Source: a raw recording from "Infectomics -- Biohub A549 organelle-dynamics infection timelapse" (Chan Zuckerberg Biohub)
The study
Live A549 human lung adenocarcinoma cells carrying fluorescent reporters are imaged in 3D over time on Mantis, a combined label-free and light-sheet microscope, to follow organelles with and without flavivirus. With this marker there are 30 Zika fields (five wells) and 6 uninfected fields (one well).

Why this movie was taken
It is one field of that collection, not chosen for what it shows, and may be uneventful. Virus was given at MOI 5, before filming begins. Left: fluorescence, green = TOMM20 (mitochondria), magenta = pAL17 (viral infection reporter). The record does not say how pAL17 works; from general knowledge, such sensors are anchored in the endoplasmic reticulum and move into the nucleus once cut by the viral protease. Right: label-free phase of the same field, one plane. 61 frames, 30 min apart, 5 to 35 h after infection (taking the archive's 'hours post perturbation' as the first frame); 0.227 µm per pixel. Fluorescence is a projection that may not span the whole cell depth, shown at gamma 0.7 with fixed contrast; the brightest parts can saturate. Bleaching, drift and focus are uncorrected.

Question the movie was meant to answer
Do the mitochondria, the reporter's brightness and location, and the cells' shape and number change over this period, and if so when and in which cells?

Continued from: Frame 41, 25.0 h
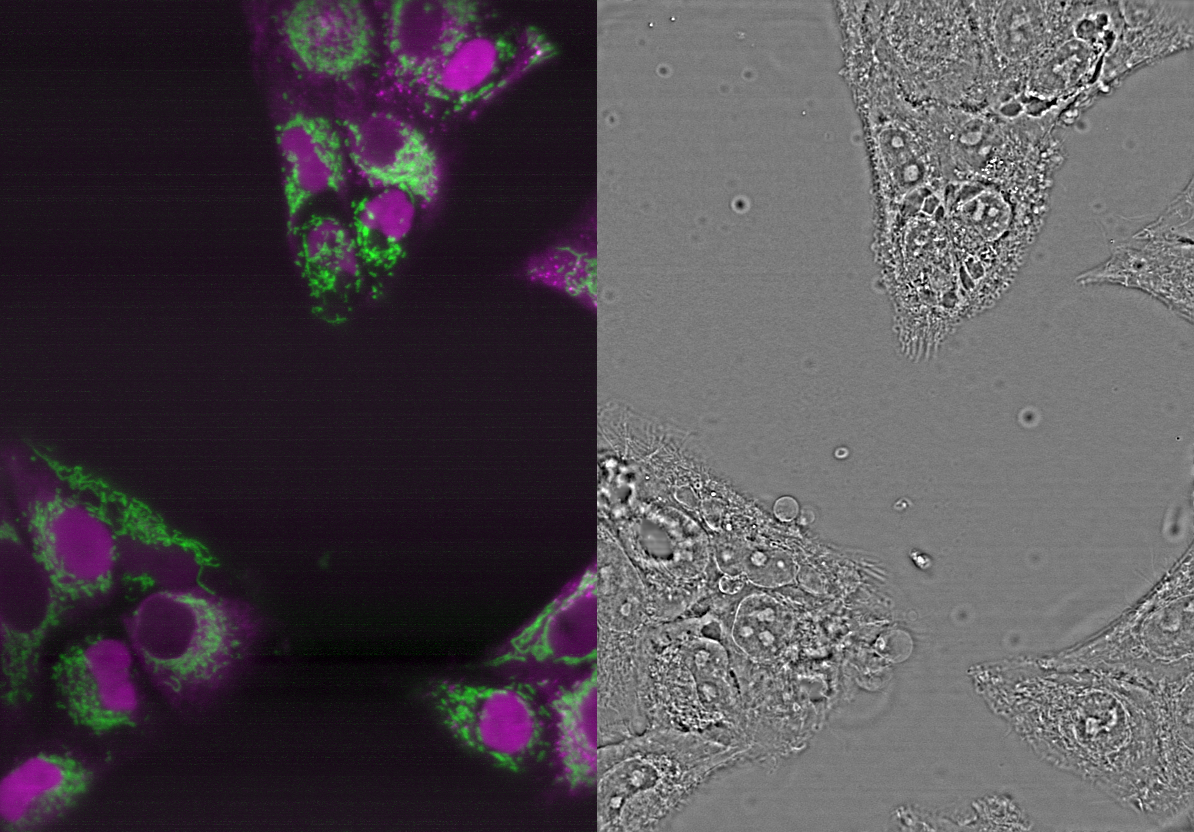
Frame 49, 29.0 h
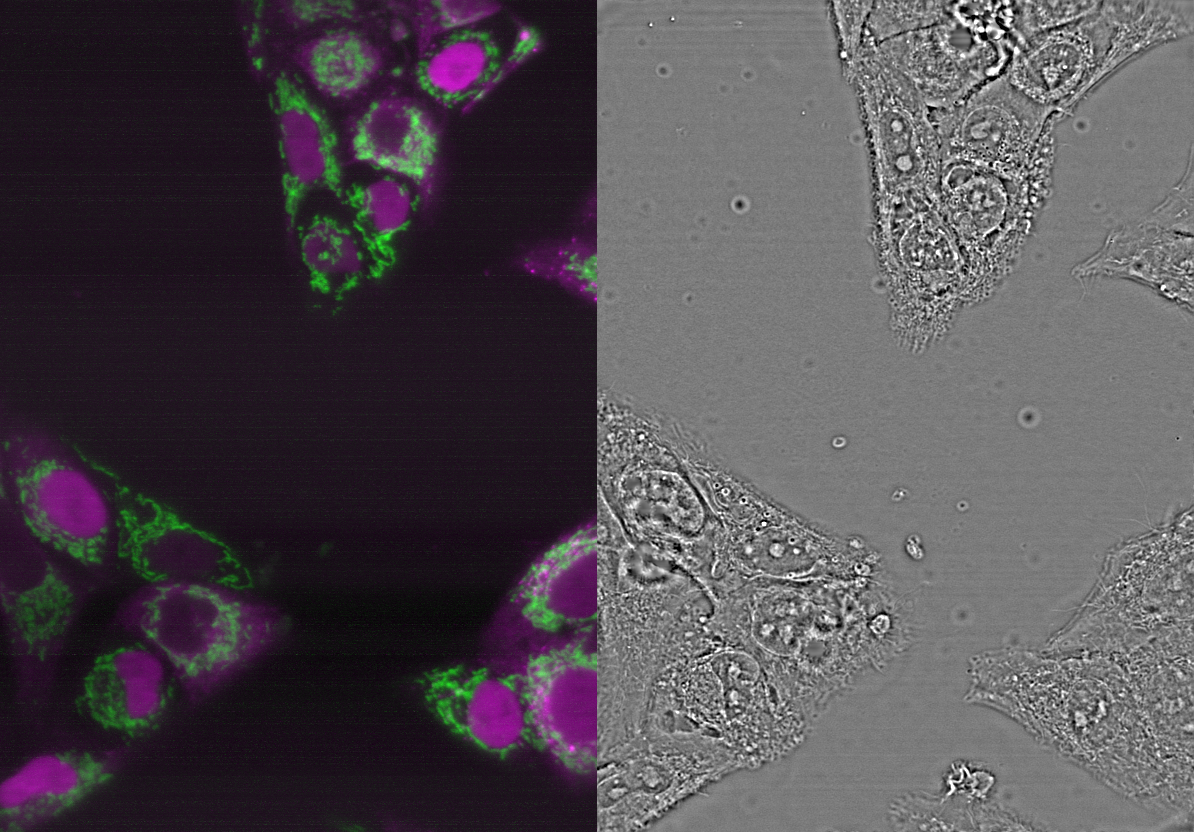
Death and division now occur side by side, and neither follows nuclear pAL17 strictly. Near the top of the upper island, a cell with a dim nucleus and dense mitochondria loses its TOMM20 signal between 26.5 and 27.0 h. Ballooned membranes stand in its place by 27.0 h and later collapse into refractile debris, so it probably died and lysed. The bright far-edge cell beside it survives. Death may precede detectable cleavage, or have another cause.

Its other neighbour, a large cell with a dim nucleus, enters mitosis just as it dies. Still flat at 27.0 h, that cell is a round body on retraction fibres at 27.5 h, with a chromosome plate that excludes pAL17. By 28.0 h it has given way to compact cells with mitochondria ringing dim nuclei, so it completed division and neither reporter entry nor death followed at once.

The tip cell's daughters partly recover: the clear vacuoles between them shrink and TOMM20 forms longer strands again, so the earlier vacuolation was not a one-way path to death.

In the lower island, filled nuclei stay bright, while the leading cells keep dim nuclei and threadlike mitochondria even as one grows coarse vesicles near its nucleus. Across the gap, a cell withdraws its tapered front from 27.0 h and gathers its mitochondria around a still-dim nucleus, suggesting a switch in motility rather than mitochondrial collapse.

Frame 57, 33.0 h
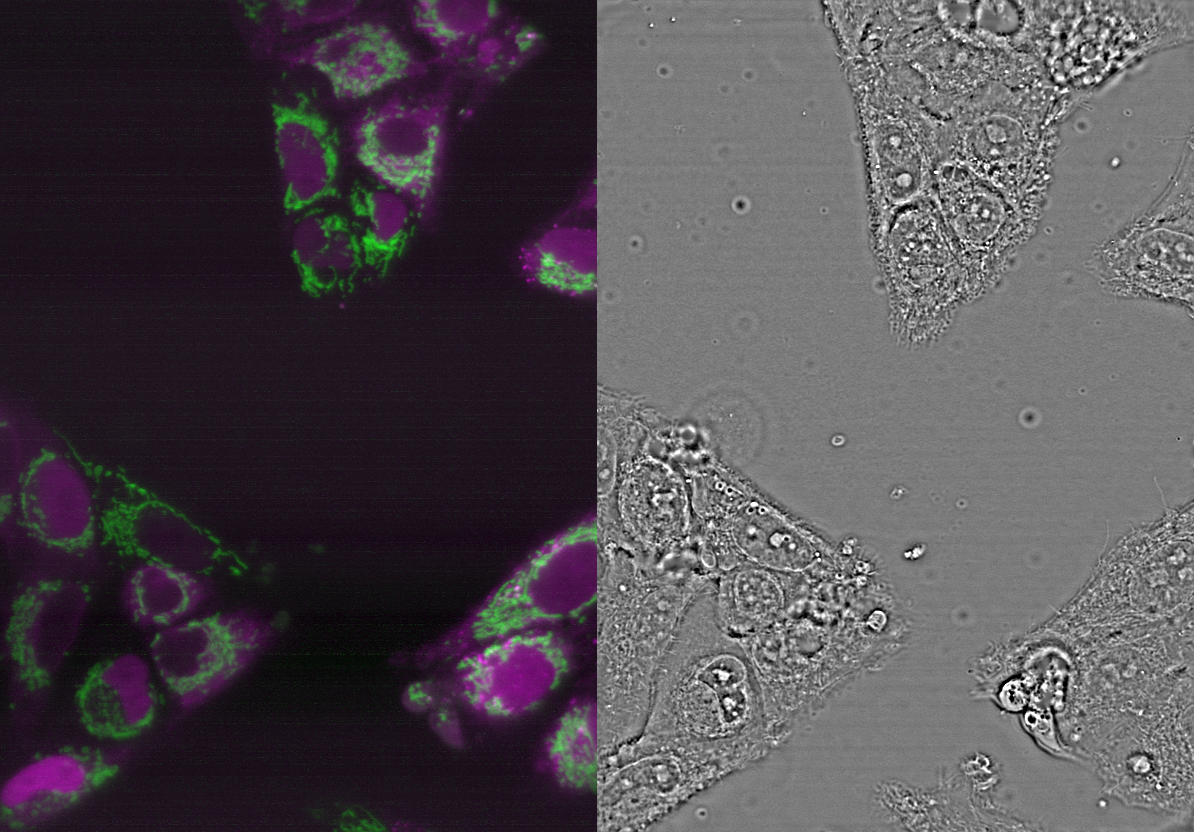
Fates now vary sharply: two strongly pAL17-filled cells die while several others divide. Across the gap, the first shrinks into a knobbly ball by 29.5 h, leaving retraction fibres as its mitochondria crowd around a condensed nucleus. By 30.0 h its nuclear pAL17 has broken into separate round bodies and its TOMM20 into dots, in remnants that persist to 33.0 h. This shrinkage with nuclear fragmentation fits apoptosis, with slower loss of contents than in the earlier lysis. The upper island's far-edge cell keeps its filled nucleus until 32.5 h, then abruptly becomes a blebbed mass with only small pAL17 remnants. Its long bright phase before death strengthens the case for infection, without proving it.

Division continues in cells of both reporter states. At the rear of the lower island a dim-nucleus cell rounds at 29.5 h, and a daughter respreads from 30.0 h, still dim. The lower island's lead cell rounds at 32.0 h and becomes two compact daughters by 32.5 h, with nuclei still dim at 33.0 h. Across the gap, a large cell next to the apoptotic one divides between 29.5 and 30.5 h, its daughters' nuclei returning somewhat brighter than the parent's, and a cell at the field edge rounds at 31.0 h and respreads with a filled nucleus by 32.0 h. Mitosis alone therefore does not fill nuclei; daughters probably re-import whatever reporter can already enter.

The lower island's upper filled nucleus fades to under half, so nuclear pAL17 does not always keep rising. General bleaching cannot explain this, as the nucleus at the lower corner holds its brightness; loss of reporter or nuclear flattening could.

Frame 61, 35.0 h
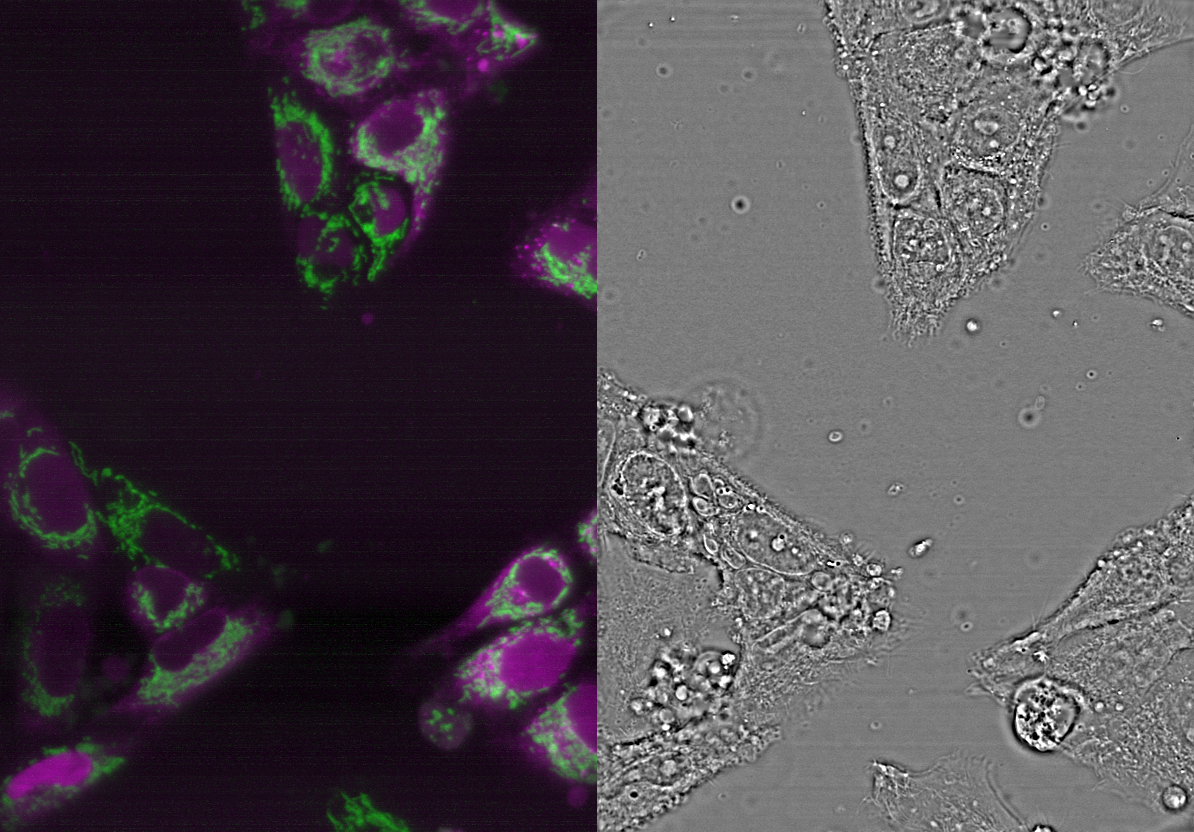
The system ends with death and division side by side. In the lower island, the cell with a compact mitochondrial mass dies abruptly. Its pAL17-filled nucleus, squeezed to an indented crescent by that mass, had stayed brighter than its cytoplasm since about 17 h. The cell is intact at 34.0 h, but by 34.5 h it is a heap of ballooned vesicles without TOMM20 or nuclear pAL17, so its membrane probably ruptured. Its sister at the island's lower corner, born in the same division at the start, keeps an equally long-filled nucleus and survives to 35 h, so reporter entry alone does not set the time of death.

Across the gap, a cell whose nucleus is only moderately labelled, a little below its cytoplasm, rounds by 34.5 h around what looks like a metaphase plate, which excludes pAL17. By 35.0 h one daughter is respreading with threadlike mitochondria, and its sister is probably just entering view at the field edge. The visible daughter's small nucleus already contains pAL17, slightly brighter than the parent's, supporting rapid re-import, whereas the lower island's daughters stay dim as they flatten.

The apoptotic remnant rounds into a vesicle-filled body still holding TOMM20 dots. Overall, nuclear pAL17 precedes several deaths but blocks neither division nor survival to 35 h, and mitochondria fail mainly at death. Infection remains likely but unproven cell by cell.

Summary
Zika virus builds its replication sites on ER membrane, and its protease probably frees pAL17 to enter nuclei, while TOMM20 follows the mitochondria. The A549 cells begin at 5 h as spread, motile islands with threadlike mitochondria and baseline pAL17 in some nuclei. A lower-island cell divides by 5.5 h and two upper-island cells between 8.5 and 10 h. pAL17 then brightens in selected nuclei, first in the upper island by 14 h, in the lower island by 17 h, and across the gap by 17–21 h, while neighbours stay dim. The tip cell's daughters become vacuolated with fragmented mitochondria from 17 to 25 h, then partly recover by 29 h. Deaths begin at 23.5 h and continue to 34.5 h. Most follow nuclear pAL17 filling, but a dim-nucleus cell is probably lost at 27 h. Division never stops, with further mitoses near 19.5, 27.5, 29.5, 30, 31, 32 and 34.5 h, mostly in cells with dim or moderate nuclei. The infected culture thus becomes a mosaic of dying, dividing and persisting cells, with mitochondrial networks mostly kept until death.

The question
The movie answers partly. The reporter clearly changes location: nuclei fill cell by cell, mainly from 12 to 25 h, while the cytoplasm dims, as comparing 10, 17 and 29 h shows. Some later fade, including the leading tip-cell daughter's after 14 h and the lower island's upper filled nucleus between 29 and 35 h, while another stays bright, so bleaching is not the whole cause. Mitochondria change most in the tip cell's daughters (17–29 h) and collapse in dying cells (23.5, 27, 29.5–30, 33 and 34.5 h). Shape changes accompany migration, mitosis and blebbing death. About ten divisions and at least five deaths occur, but cells also cross the field edge, so the net change in number is unclear. Two uninfected fields have similar labelled nuclei at 5 h but, in the frames compared, show no later filling over a darkened cytoplasm and no ballooned corpses, while another infected well shows both. Infection is therefore the likely cause across the culture, though not proven for any one cell.

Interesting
1. Reporter state appears roughly conserved through mitosis. The tip cell's daughters regain their parent's nuclear level within about half an hour, while the lower island's dim-nucleus daughters stay dim for over two hours. The later rise comes separately: of the second upper pair, one daughter fills from about 21 h and the other never does. I am moderately sure, as small new nuclei can look brighter. A non-cleavable reporter and a nuclear-envelope marker would test this.

2. Death takes at least two forms. Some cells balloon and lose TOMM20 within about half an hour (23.5, 34.5 h), whereas the cell across the gap shrinks, fragments its nucleus and keeps mitochondrial dots for hours. In A549 cells with a similar sensor, over half died within 16 h of nuclear entry and few without it (PMC5850402), so the long-lived filled nuclei and the dim-nucleus death here are notable. The difference in form is clear, but apoptosis versus another lytic pathway is a guess. Caspase and membrane-permeability dyes, with caspase or necroptosis inhibitors, could separate them.

3. Vacuolation and mitochondrial fragmentation partly reverse in the tip cell's daughters as nuclear pAL17 falls. This may mean controlled or abortive infection, or passing stress. I have low confidence in the cause. ER and lysosome markers, followed by viral RNA and NS3 staining of the same cells, would help.

